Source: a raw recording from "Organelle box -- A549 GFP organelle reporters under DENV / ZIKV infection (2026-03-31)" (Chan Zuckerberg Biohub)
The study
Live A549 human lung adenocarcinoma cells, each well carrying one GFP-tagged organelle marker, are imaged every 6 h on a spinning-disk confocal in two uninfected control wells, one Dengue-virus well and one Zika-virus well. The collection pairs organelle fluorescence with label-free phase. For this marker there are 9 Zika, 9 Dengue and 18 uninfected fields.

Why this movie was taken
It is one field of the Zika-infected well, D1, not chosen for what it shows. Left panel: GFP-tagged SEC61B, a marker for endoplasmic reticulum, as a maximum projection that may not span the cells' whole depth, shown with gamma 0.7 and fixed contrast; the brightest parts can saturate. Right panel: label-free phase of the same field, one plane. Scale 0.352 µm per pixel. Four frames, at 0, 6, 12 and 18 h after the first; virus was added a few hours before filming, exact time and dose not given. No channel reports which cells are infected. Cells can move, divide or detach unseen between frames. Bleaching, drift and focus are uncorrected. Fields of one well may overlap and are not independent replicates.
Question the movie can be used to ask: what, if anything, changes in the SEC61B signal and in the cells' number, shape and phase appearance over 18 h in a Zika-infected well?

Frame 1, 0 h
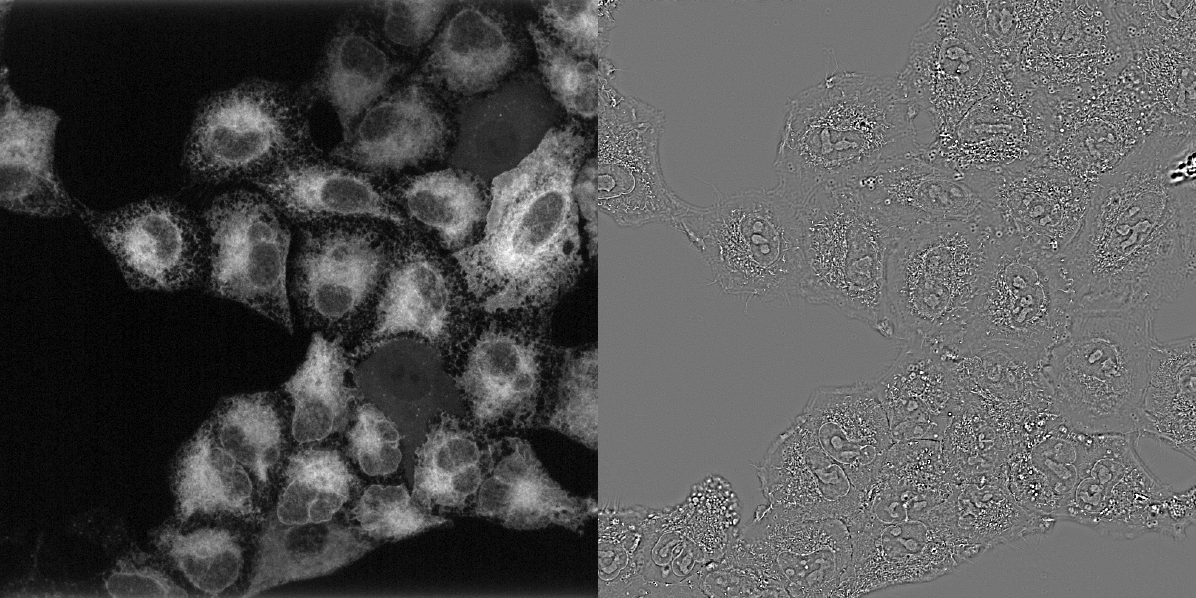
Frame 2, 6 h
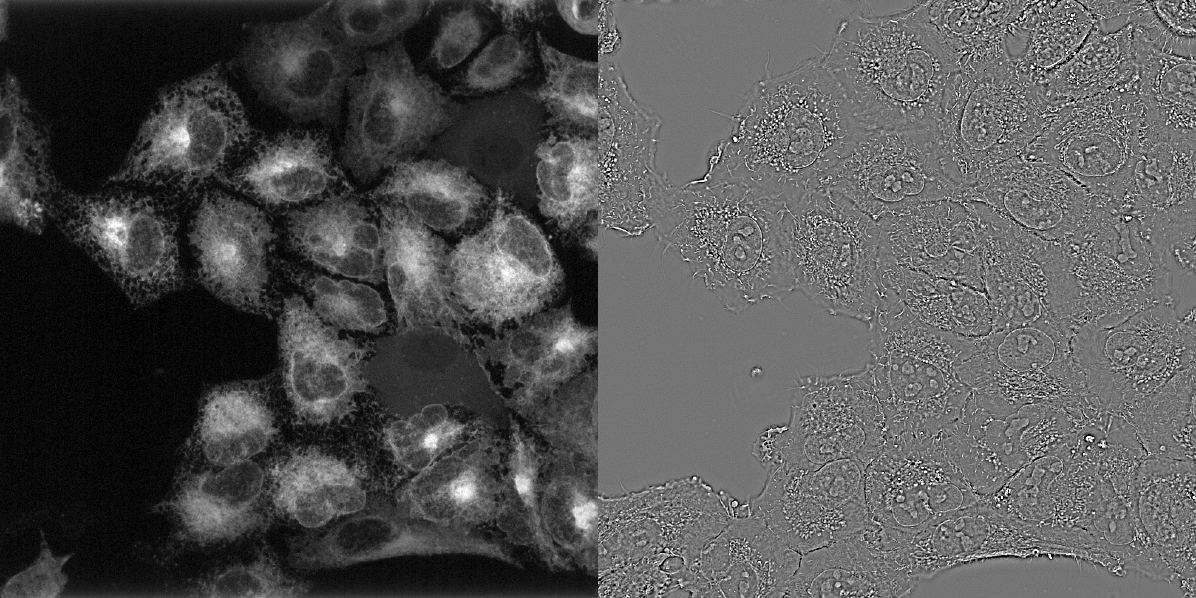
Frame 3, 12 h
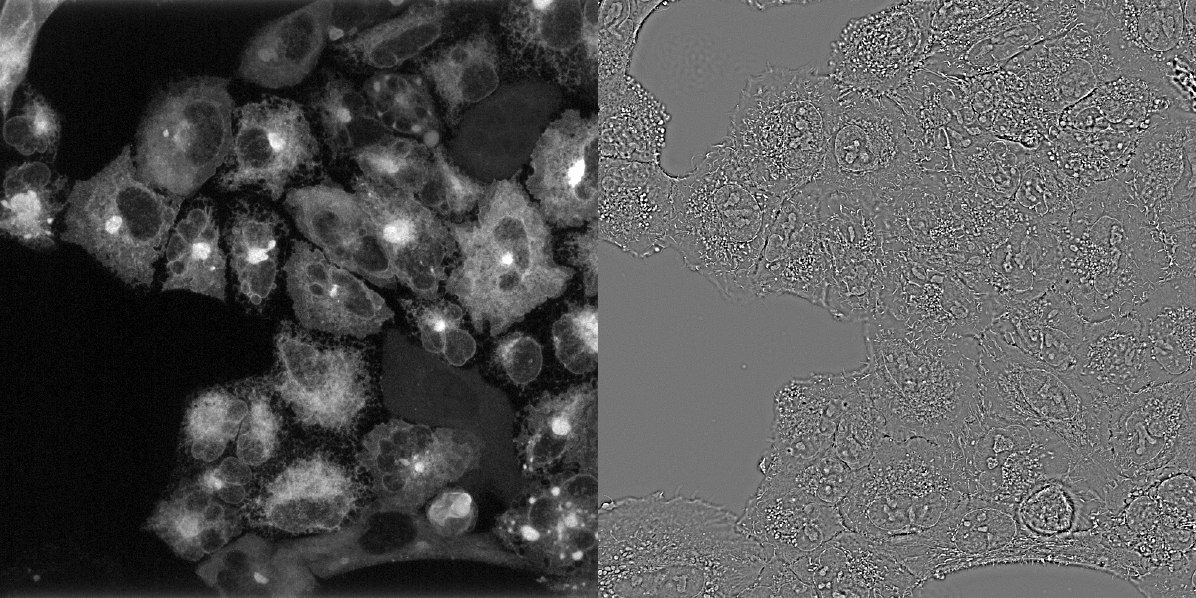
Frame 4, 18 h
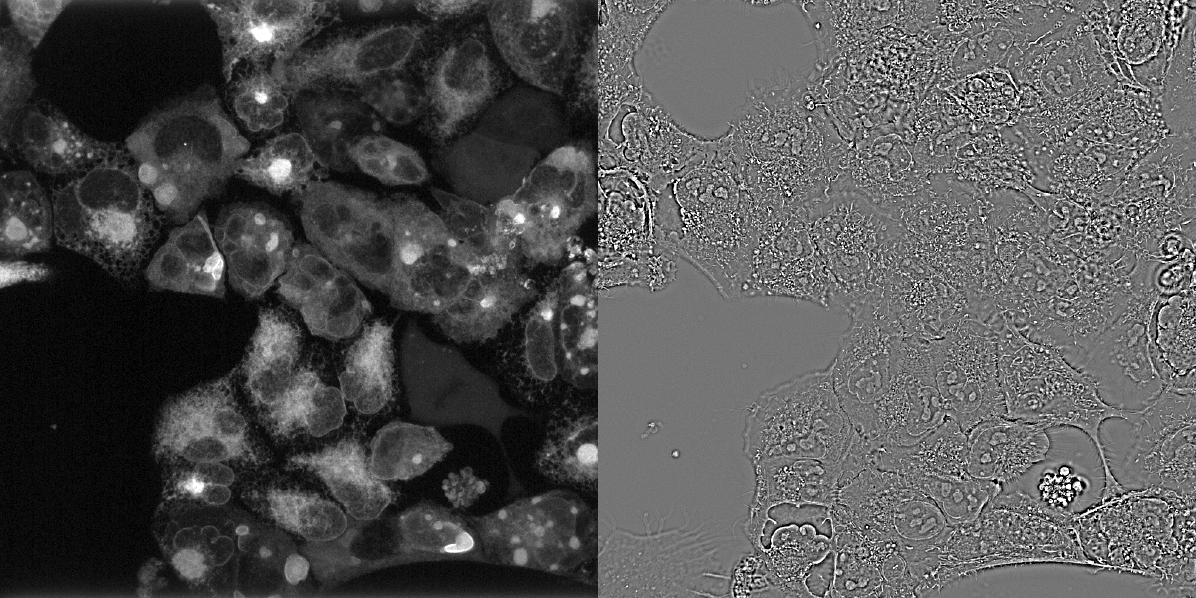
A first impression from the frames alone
ER bodies change character, from one irregular juxtanuclear focus to several rounded, smooth-edged bodies. At 6 h the foci are single, soft-edged and merge into the surrounding ER. At 18 h many bodies are round, evenly bright and sharply bounded, and some lie away from the nuclear hollow. A round outline suggests a structure that minimises its surface, such as stacked or cubic (organised smooth) ER, convoluted membrane or a condensate-like viral compartment, rather than ER simply crowding at the cell centre. This order differs from the reported inward merging of scattered clusters. Marker overexpression can also build organised smooth ER, but uninfected fields rarely show compact foci. Saturation and projection could make irregular bodies look rounder and more uniform.

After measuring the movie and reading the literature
Late Zika: more, rounder endoplasmic reticulum bodies
In three fields of one Zika-infected well, soft clumps of endoplasmic reticulum beside the nucleus gave way over 18 hours to rounder, more numerous bodies, and four of six hand-picked cells appeared to go from one main clump to several bodies while two kept one.

What could not be tested comes first. Nothing here labels virus, there are no z-stacks, frames are 6 h apart, and cells were followed by hand. What the bodies are, how they arise and why are inference.

What is seen is a change in the endoplasmic reticulum of one Zika-infected well. At the first frame SEC61B shows an ordinary network. At 6 h many cells carry a soft bright focus beside the nucleus. At 12 h the foci are compact, and by 18 h there are many round, evenly bright bodies, some far from the nuclear hollow. It occurs in 3 of 3 Zika fields and 0 of 2 uninfected fields. Compact round objects rise from 2-4 to 38-49 per Zika field and stay at five or fewer in controls; these counts include some debris. In unsaturated objects of 15-50 square micrometres circularity rises from 0.48 to 0.81.

Some measures do not help. Small objects look alike in Zika and control fields, edge sharpness separates them weakly, and Dengue foci also become more circular.

Does one focus become several? In 4 of 6 hand-picked cells, yes; only one is secure. That binucleate cell has one focus at 6 h, one dominant body of 69 square micrometres at 12 h, and at 18 h a central wedge of about 40 plus six separate smaller bodies. The wedge is not round, and total signal fell. Two of the six keep one dominant body; one of these had small bodies earlier and may have merged them. A further many-bodied cell seems to lose small bodies from 12 to 18 h. So the reader's population description holds, but a fixed order in every cell does not, and the central body is usually joined, not replaced.

The likeliest explanation is the known flavivirus replication compartment with late satellites. Splitting, new formation and delayed merging remain open, as do cubic ER, convoluted membrane and condensate. Terminal ER collapse is the main rival because dying cells are common by 18 h. Maximum projection could round outlines, hide thin bridges or hide small bodies over dense ER at 6 h, but would hardly create widely separated bodies from one.

The record reports none of this. The nearest paper opened, PMC8699624, found a spherical main viroplasm with satellites in nocodazole-treated Zika cells, and in 11% of untreated ones. Live imaging in HeLa found inward merging. What is left as new is small: a drug-free, live, late appearance of separate bodies in some cells. A microtubule and dsRNA label, filmed every few minutes, would decide it.

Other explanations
1. Display or projection artefact as the whole effect: about 4%. Gamma and saturation are largely excluded by linearised, unsaturated, size-matched objects and by controls under the same display. Maximum projection could round outlines, hide thin bridges between bodies or stack bodies at different heights; it cannot easily make widely separated bodies from one. It could have hidden small bodies over dense ER at 6 h, which is not excluded.
2. Terminal cell stress or ER collapse: about 22%. For: blebbing cells, debris, blisters and loss of network at 18 h. Against: the secure cell is spread with intact nuclei and peripheral network.
3. Marker-driven organised smooth ER promoted by infection: about 10%. For: round bright bodies typical of it. Against: bright uninfected cells lack visible bodies, though the brightest is partly saturated, which could hide a focus.
4. Mixed cells rather than one sequence: about 10% as the full account. For: 2 of 6 stay single, and the cells were hand-picked. Against: the secure cell and three probable ones.
5. Lysosomal, ER-phagy or engulfed debris: about 5% for the main bodies; probably true of some counted objects. Phase gives no distinct outline.

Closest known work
Nearest: PMC8699624 (opened by passages): Zika viroplasm in SNB19 cells; with nocodazole, a spherical main viroplasm plus ER-containing satellite fragments, with dsRNA and some viral proteins, in 73% of infected cells versus 11% with microtubules. Same: round main body and peripheral satellites, also drug-free in a minority. Differs: fixed 24 h p.i., other cell line. Left as new: only the live late time order, one then several, in 4 of 6 picked cells.
PMC10754076 (opened by passages): live ZIKV-infected HeLa; many clusters grow, merge and converge by about 28 hpi; division rarely recorded. Same compartment type; other order, and the time since infection here is unknown.
PMC13517270 (opened by passages): NS3 alone makes a spherical ER-recruiting compartment; shape differs with strain.
PMC7708840 (opened by passages): Sec61b-GFP U87, dense crescent-shaped matrix, fixed 48 h.
PMC5915449 (opened by passages): Vero; scattered RNA at 8 h, perinuclear factories from 12 h; Dengue lacks obvious factories.
PMC9640912 (opened by passages): live Dengue, perinuclear ER signal rises over 20 h.
PMC7860610 (opened by passages): perinuclear viroplasm-like compartments by EM.
PMC8430881, PMC2737311 (not opened; abstract openings): OSER from overexpressed ER proteins.
PMC9555206 (not opened; abstract opening): Zika paraptosis vacuoles; the bodies here are filled.

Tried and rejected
First loose detector outlined ordinary bright ER in controls; its counts were dropped for shape-gated and size-matched ones. ZIKV_4 'left' to 18 h rejected for uncertain identity, although it would speak against the order. In a check the 18 h tile of 'Z2 right' is not clearly the same cell and was dropped; the 6 h tile of 'Z8 single' is another cell, so only 12-18 h was used. Lower-right ZIKV_4 was used only for 12-18 h. Blind tracking and bodies per segmented cell were not done. A sixth movie was refused. A Zika-Dengue difference is not claimed: one Dengue field, doses unknown.

